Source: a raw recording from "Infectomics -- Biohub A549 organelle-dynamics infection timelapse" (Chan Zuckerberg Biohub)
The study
Live A549 human lung adenocarcinoma cells carrying a fluorescent organelle reporter and a viral-infection sensor are filmed in 3D by light-sheet fluorescence and label-free microscopy, uninfected or infected with Zika or dengue virus. With this marker, the record lists 12 uninfected fields and 12 dengue fields (MOI 5).

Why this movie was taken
It is one uninfected control field (well B4, no virus or vehicle added) from a collection made to follow organelles during infection; nobody chose it for what it shows. Top: green = SEC61B (endoplasmic reticulum), magenta = mCherry infection sensor. From general knowledge, not the record, such sensors are anchored in the endoplasmic reticulum and move into the nucleus when cut by the viral protease. Bottom: label-free phase of the same field, one plane. 50 frames, 26.6 min apart, 3.5 to 25.24 h after the other wells were infected (taking the archive's time as the first frame); 0.182 µm per pixel. Fluorescence is a projection that may not span the cells' whole depth, shown with gamma 0.7 and fixed contrast; the brightest parts can saturate. Bleaching, drift and focus are uncorrected. Fields of one well may overlap, so they are not independent replicates.

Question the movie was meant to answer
Without virus, how do cell shape, the endoplasmic reticulum marker and the sensor's location and brightness behave over about 22 h?

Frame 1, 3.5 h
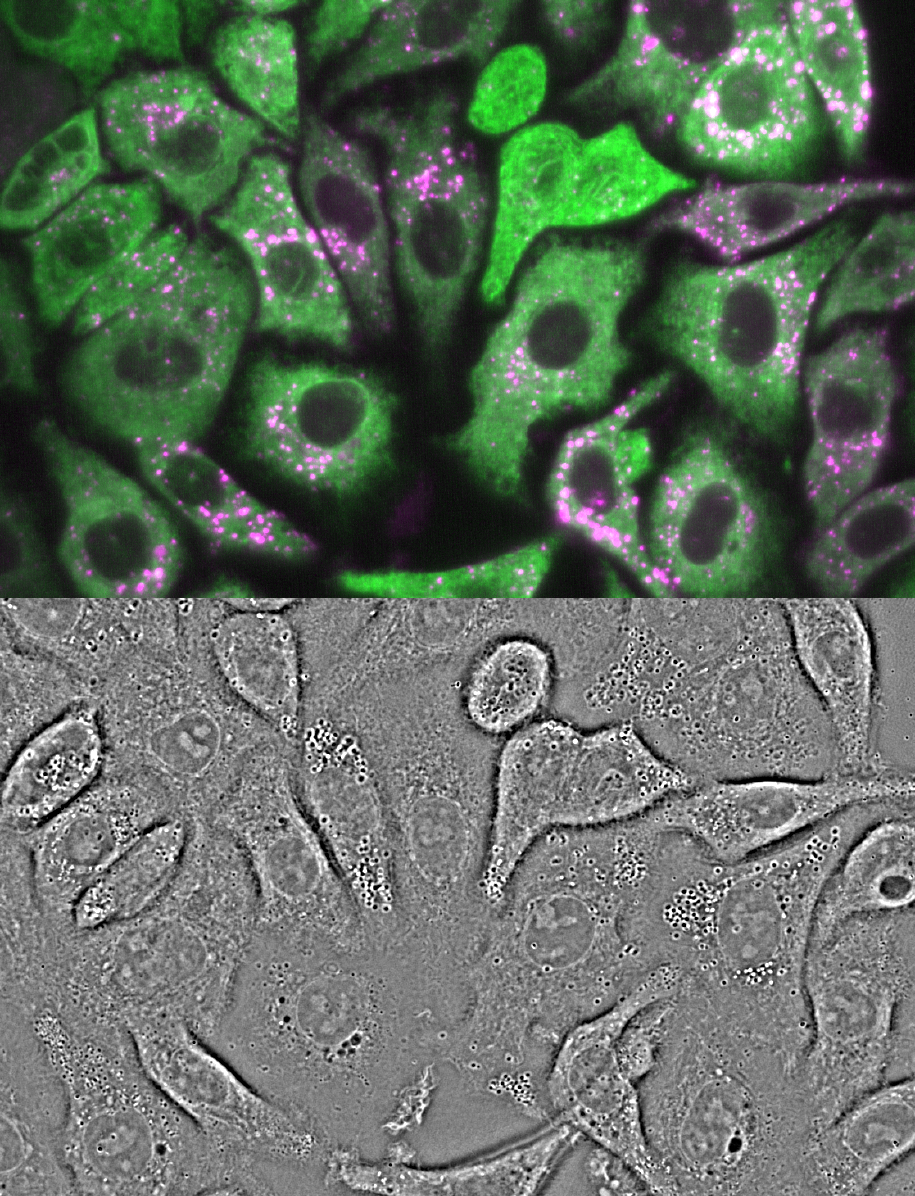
These A549 cells, a lung adenocarcinoma line with features of alveolar type II cells, are in a resting, mostly spread state. SEC61B, a subunit of the translocon that passes new proteins into the endoplasmic reticulum (ER), marks a network that fills the cytoplasm and is continuous with the nuclear envelope, hence the dark nuclei and the bright rim around some of them. Dengue and Zika viruses replicate on this membrane, and their protease should free the sensor's mCherry to enter the nucleus. With no virus here, the movie asks how much ER, sensor and shape vary on their own.

At this point nuclei are largely free of sensor, as expected without protease. Much of the mCherry sits in puncta, often clustered beside the nucleus, rather than only in a smooth ER pattern. These are probably lysosomes, where mCherry resists degradation, though aggregates are possible. Their load differs widely between neighbours, as does SEC61B, so the baseline is already heterogeneous. The two-lobed cell or pair and the rounded cell beside it look brightest for SEC61B, perhaps partly because they are thicker. Phase shows nucleoli in flat cells and clusters of refractile granules, probably lipid droplets or lamellar bodies. One cell holds large vacuoles that exclude ER. Open gaps leave room to migrate and divide.

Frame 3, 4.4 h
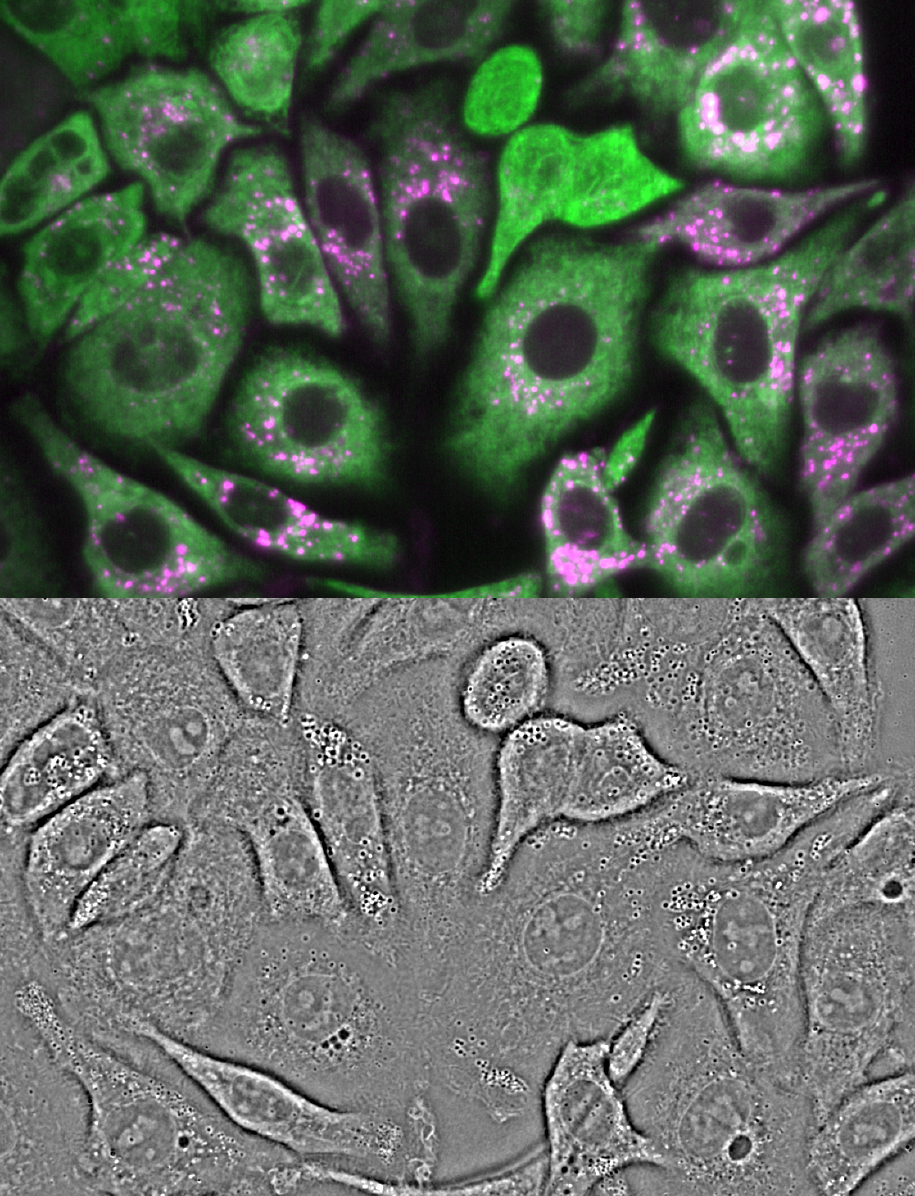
The cells are crawling and reshaping without virus, and the ER is remodelled with them. The large central cell turns its narrow, ragged lower extension into a broad fan over the open space within about 50 min, probably by actin-driven lamellipodial spreading. SEC61B follows into the fan but fades toward its edge, as expected where cytoplasm thins, so the dimmer signal need not mean lost ER. The spindle cell at lower left also lengthens into the gap.

The punctum-rich cell on the far side of the gap does the opposite: it withdraws its long upper process between 3.9 and 4.4 h. Its puncta crowd at its lower end, so local mCherry brightens probably by packing rather than new sensor. A small SEC61B-bright body beside it becomes exposed and elongates; whether it is a small cell or a fragment is unclear.

In its right-hand neighbour, an ER-excluding vacuole enlarges beside the nucleus. Nuclei show no clear mCherry gain; streaks over one are probably overlying puncta.

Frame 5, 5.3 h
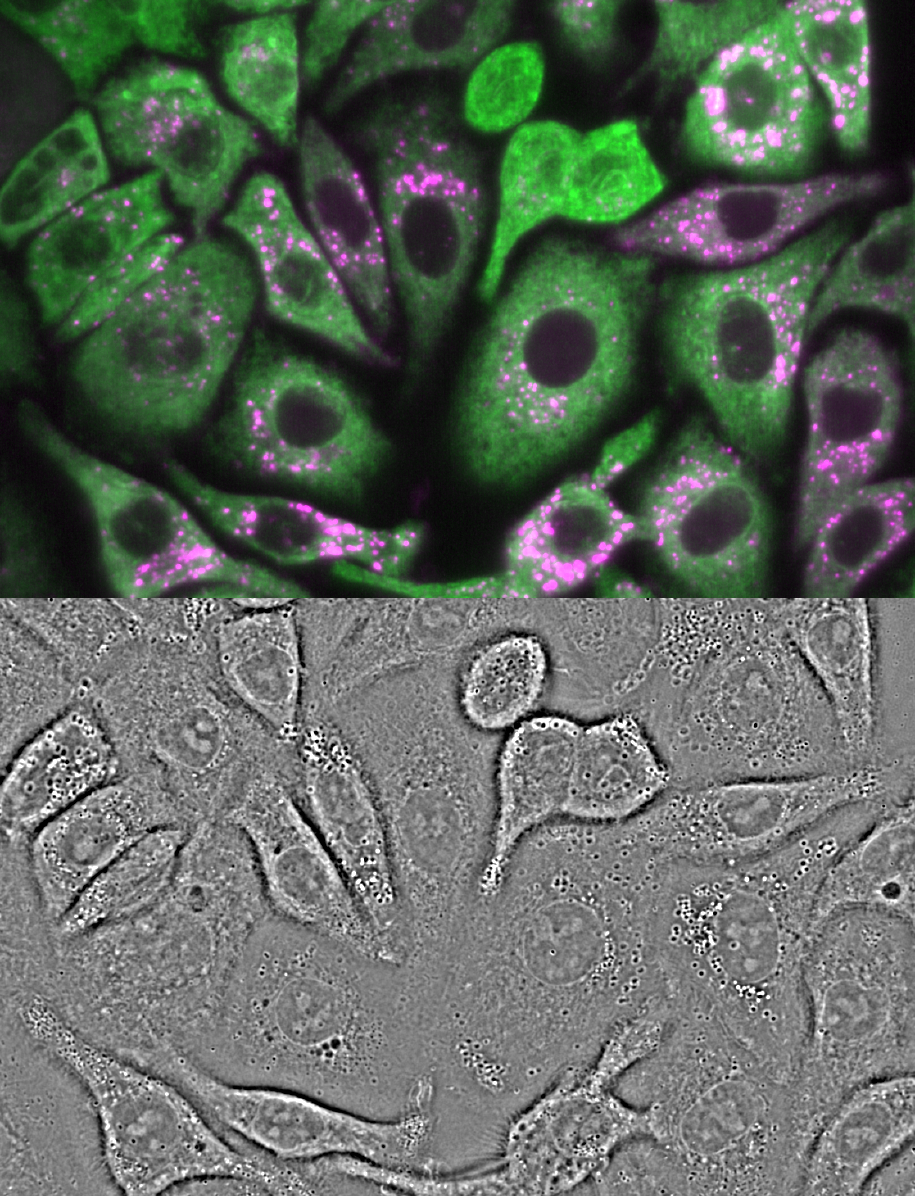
The cells keep migrating, and their organelles redistribute within them. The punctum-rich cell that withdrew its process re-spreads between 4.4 and 5.3 h, and its packed puncta disperse around the nucleus. This supports packing, rather than new sensor, as the cause of the earlier local brightening. The SEC61B-bright body beside it broadens, carries puncta and now touches it in phase. It could be an arm of this cell, or the far end of the elongated lower-edge cell, which runs up to the punctum-rich cell from the other side and could pass across it.

The neighbour's ER-excluding vacuole is lost from both fluorescence and phase by 4.8 h. It probably fused or emptied, as large endocytic vacuoles can, though movement out of the imaged depth is possible.

The two-lobed SEC61B-bright structure retracts its pointed right end after 4.8 h, exposing a boundary between lobes that favours two adjoining cells. To its left, one cell narrows into a tapered spindle, while the lower spindle cell sends puncta into its lengthening tip. Nuclei still show no clear sensor gain.

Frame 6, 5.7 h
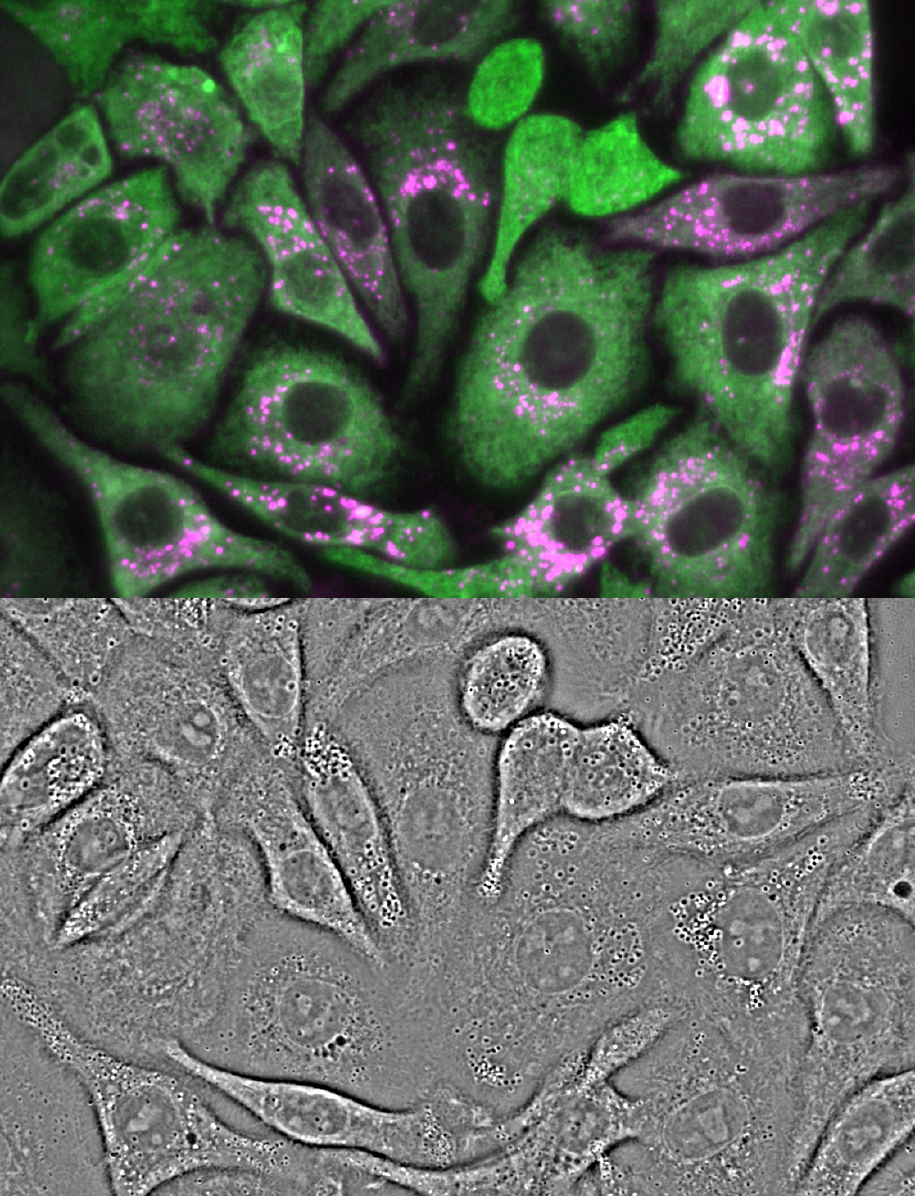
The lower spindle cell is turning its narrow leading tip into a broad front as it enters the gap. Phase shows the same spreading, so it is not just a change in ER signal. SEC61B fills this front while most puncta stay nearer the nucleus, so ER seems to follow the protrusion more closely than the probable lysosomes do. The punctum-rich cell sends a short point toward it, and the SEC61B-bright process between them widens, narrowing the gap. The likely driver is actin protrusion with new adhesion.

The slender cell among the flat cells at left loses much of its distinct SEC61B and mCherry signal, yet phase still shows it intact. Nuclear outlines also fade in the SEC61B-bright pair. Both probably reflect a shift in the fluorescence depth sampled, rather than lost ER or sensor. The large flat cell beside the slender one changes further: its SEC61B-poor nuclear area shrinks and blurs, and its nuclear rim becomes hard to see in phase too, so early mitotic entry is possible besides depth. Nuclei in the other flat cells still gain no clear mCherry, consistent with an uncut sensor.

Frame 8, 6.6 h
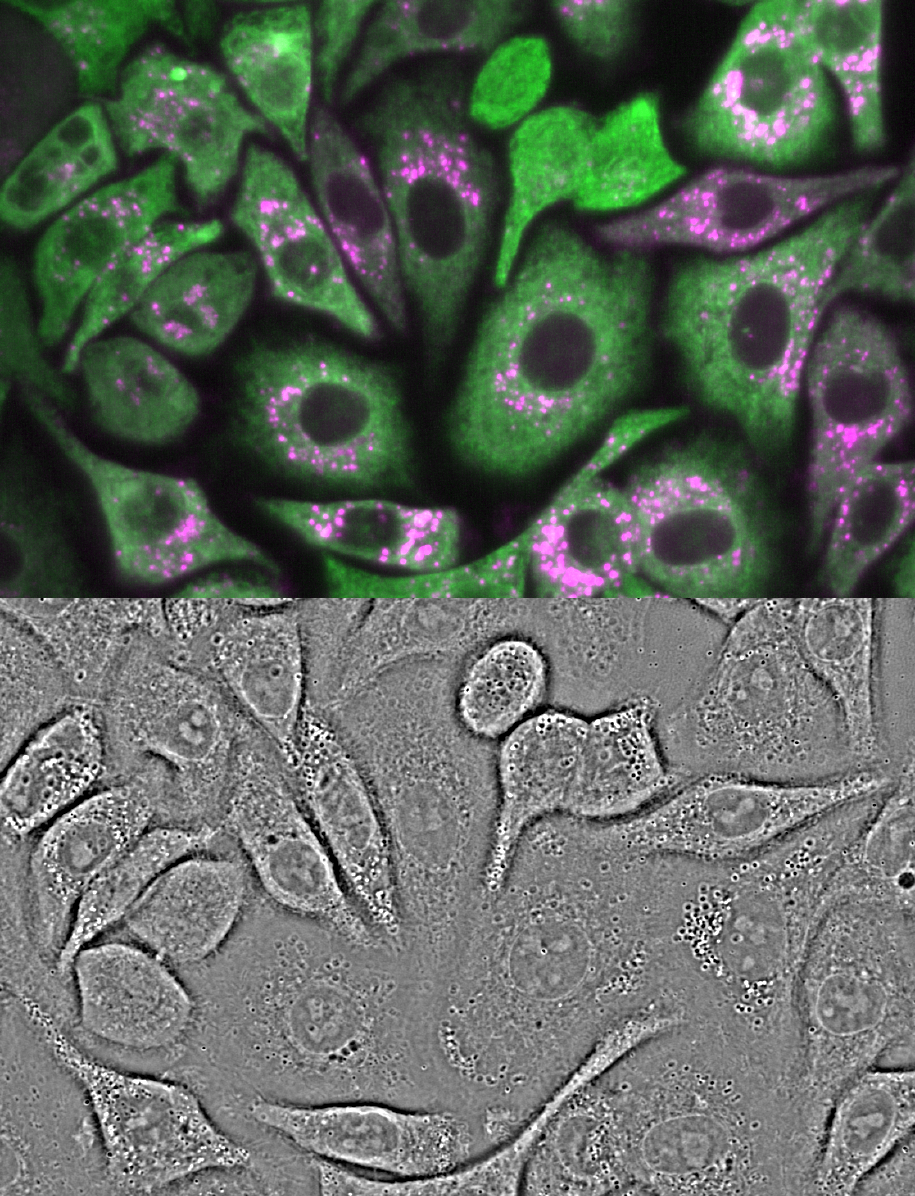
The large flat cell at left divides, showing that this uninfected population is cycling. By 6.2 h it has pulled into a ball, leaving fine retraction fibres, and by 6.6 h two adjoining daughters occupy its place. Rounding usually reflects actomyosin tension and reduced adhesion, making room for the spindle. The daughters share the SEC61B-marked ER, but visible mCherry puncta cluster mainly in the upper one, so division may help generate uneven sensor load. Neither shows a clear dark nucleus yet, so sensor location cannot be judged there; established nuclei elsewhere remain free of a clear mCherry gain.

The slender cell beside them regains ER and puncta signal, supporting a depth effect at 5.7 h. The lower spindle cell withdraws its rear tail, as crawling cells do.

The SEC61B-bright arm now runs continuously into the elongated cell along the lower edge, so it probably belongs to that cell and merely crosses the punctum-rich one.

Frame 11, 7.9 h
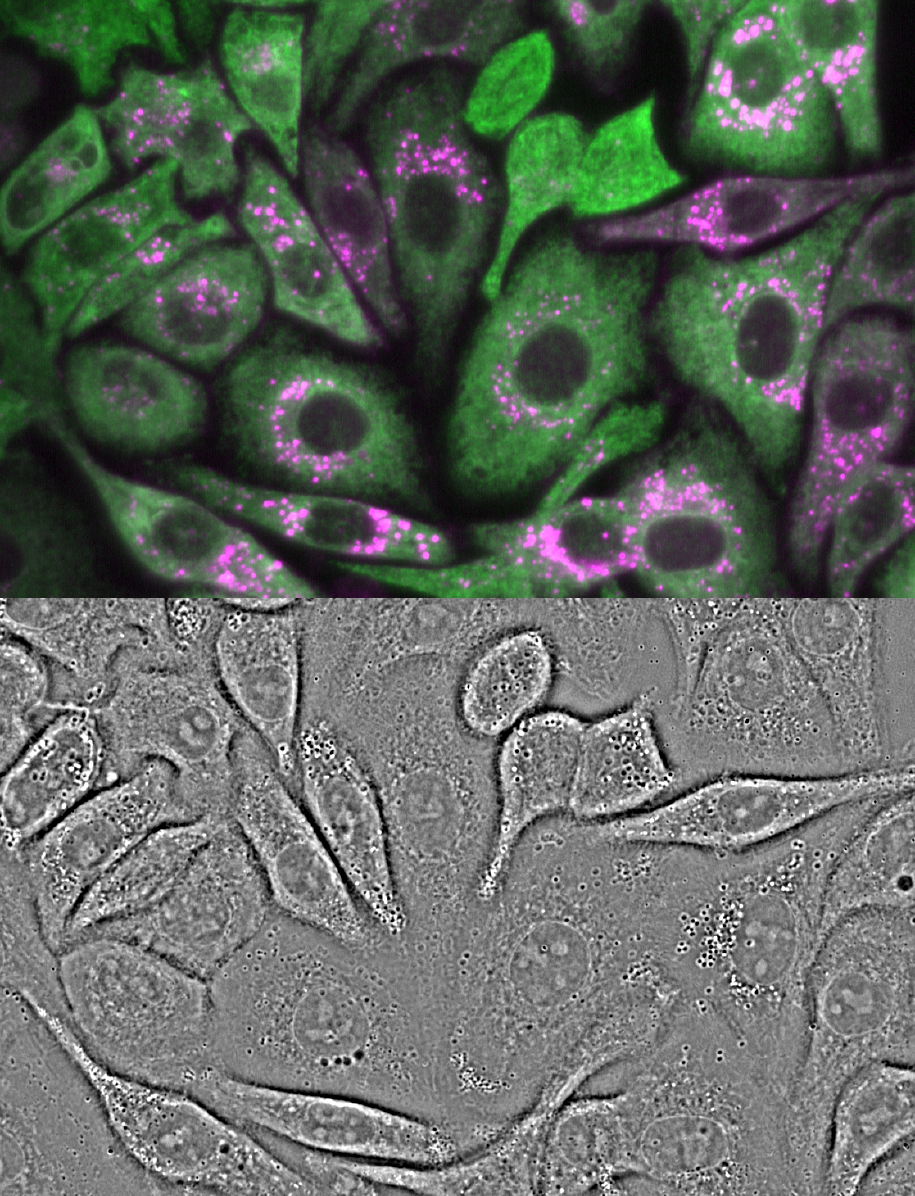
The two daughters are leaving mitosis and returning to a spread interphase state. Between 6.6 and 7.9 h they flatten from domes into broad polygonal cells, probably rebuilding adhesions. Nucleoli reappear in phase, and SEC61B-poor nuclei become recognisable from 7.0 h. The upper daughter's scattered puncta gather to one side of its nucleus, as expected when lysosomes return to the microtubule-organising centre; the lower daughter still has few. Their nuclei show no lasting diffuse mCherry, so this division produced no obvious false-positive sensor signal.

Several other nuclei look slightly hazier with mCherry at 7.0 h, when SEC61B dips across the whole field, but most hold no more mCherry then than at 6.6 or 7.9 h. This favours a change in depth sampled over cleavage. Only the large nucleus near the lower edge and that of the punctum-ringed flat cell are slightly higher, by about a tenth, and stay so.

The punctum-rich lower spindle cell narrows its broad front and extends its rear again, so it is switching between protrusion at its two ends rather than crawling persistently. Nearby, the SEC61B-bright arm flattens into a paddle-like tip, suggesting renewed adhesion.

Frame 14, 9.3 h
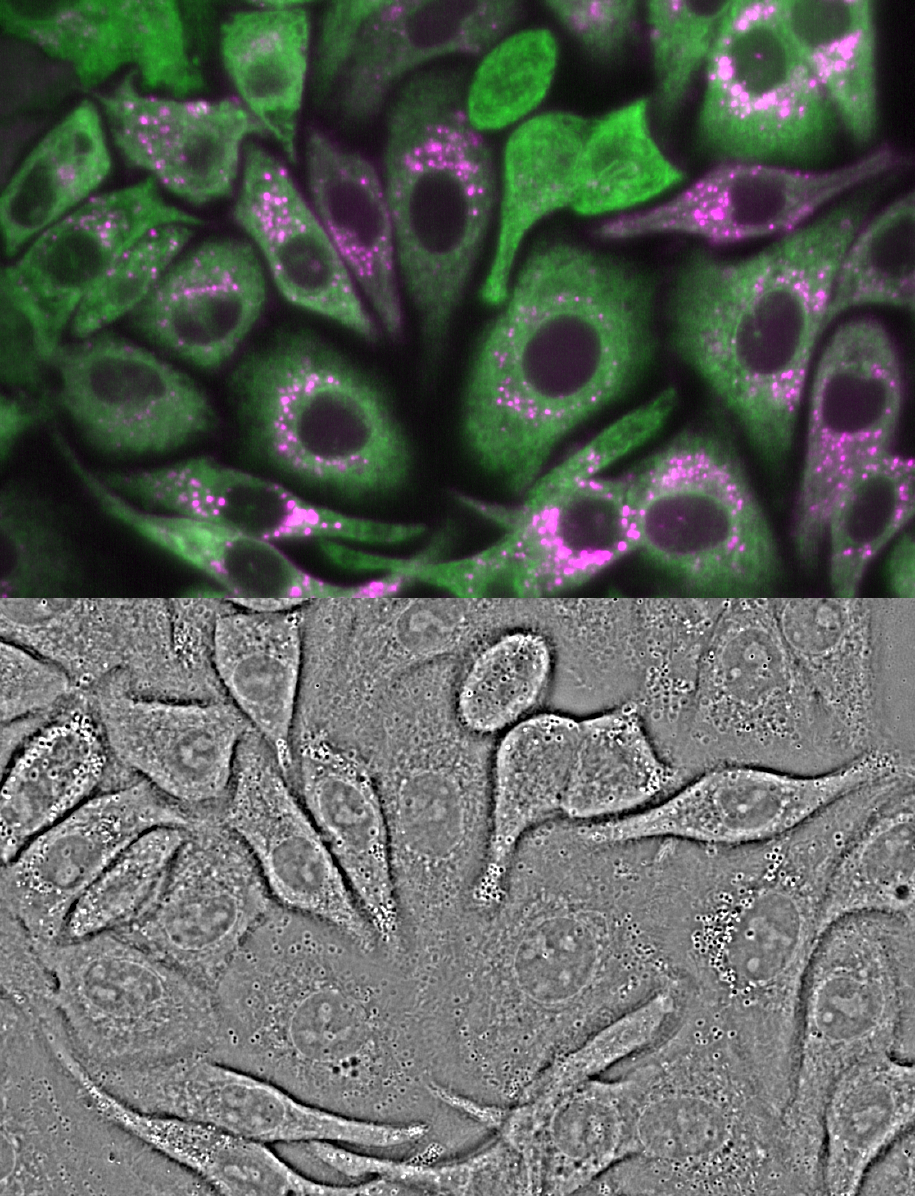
The two neighbouring spindle cells near the lower edge are migrating past each other in opposite directions, so this is active single-cell movement, not field drift. The upper one's nucleus shifts about 15 µm in 1.3 h, away from the arm-bearing cell, and the lower one's about 14 µm toward it. In the upper cell, puncta travel with the nucleus and pack against its trailing side from 8.4 h, while SEC61B-marked ER still fills the narrowing, punctum-poor tail. Probable lysosomes therefore seem held near the cell centre, perhaps by dynein, while ER spans the whole cell. The local mCherry brightening again fits packing.

The arm loses its paddle shape, becoming a narrow refractile rod, and its cell shows a second branch by 9.3 h, so the suggested adhesion did not hold its spread form.

The lower daughter flattens further; the upper's puncta briefly align along its nucleus. Most nuclei hold steady in mCherry. The large nucleus near the lower edge is about a fifth above its starting level, far too little to suggest cleavage and perhaps from sampled depth.

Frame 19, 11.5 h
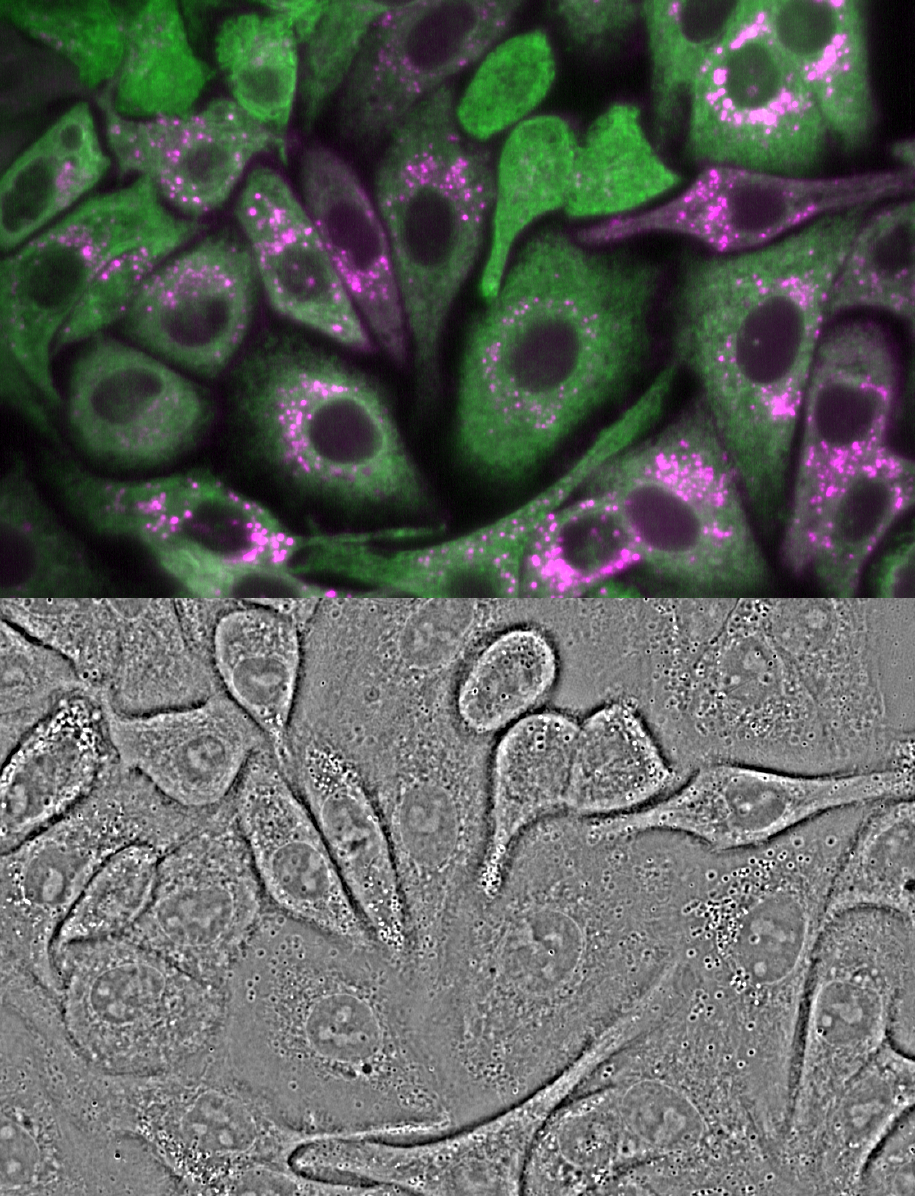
The arm-bearing cell along the lower edge consolidates into a broad bipolar spindle, probably by spreading one end while keeping the other under tension. By 11.5 h its second branch is gone, its left process has widened into a blunt end, and its former rod-like arm tapers smoothly out of the body. SEC61B runs through both ends, supporting one cell, with scattered puncta in the body.

The upper spindle cell stops advancing: its body flattens in phase and its packed puncta loosen, leaving only a thin SEC61B-containing tail. Again, mCherry brightness follows packing.

Above it, the punctum-ringed flat cell turns angular and pushes a tip into the gap from 10.6 h. Its puncta gather on the opposite side of the nucleus, which suggests polarisation.

About 5 h after division, the lower daughter still has few puncta while the upper carries a cap, so the unequal load persists. The large nucleus near the lower edge gains mCherry haze by 10.2 h and keeps it to 11.5 h, about 40% above its starting level. Most other nuclei are steady, and it remains clearly dimmer than its own cytoplasm. More cytoplasm in the sampled depth, or a little free mCherry, could explain this without cleavage.

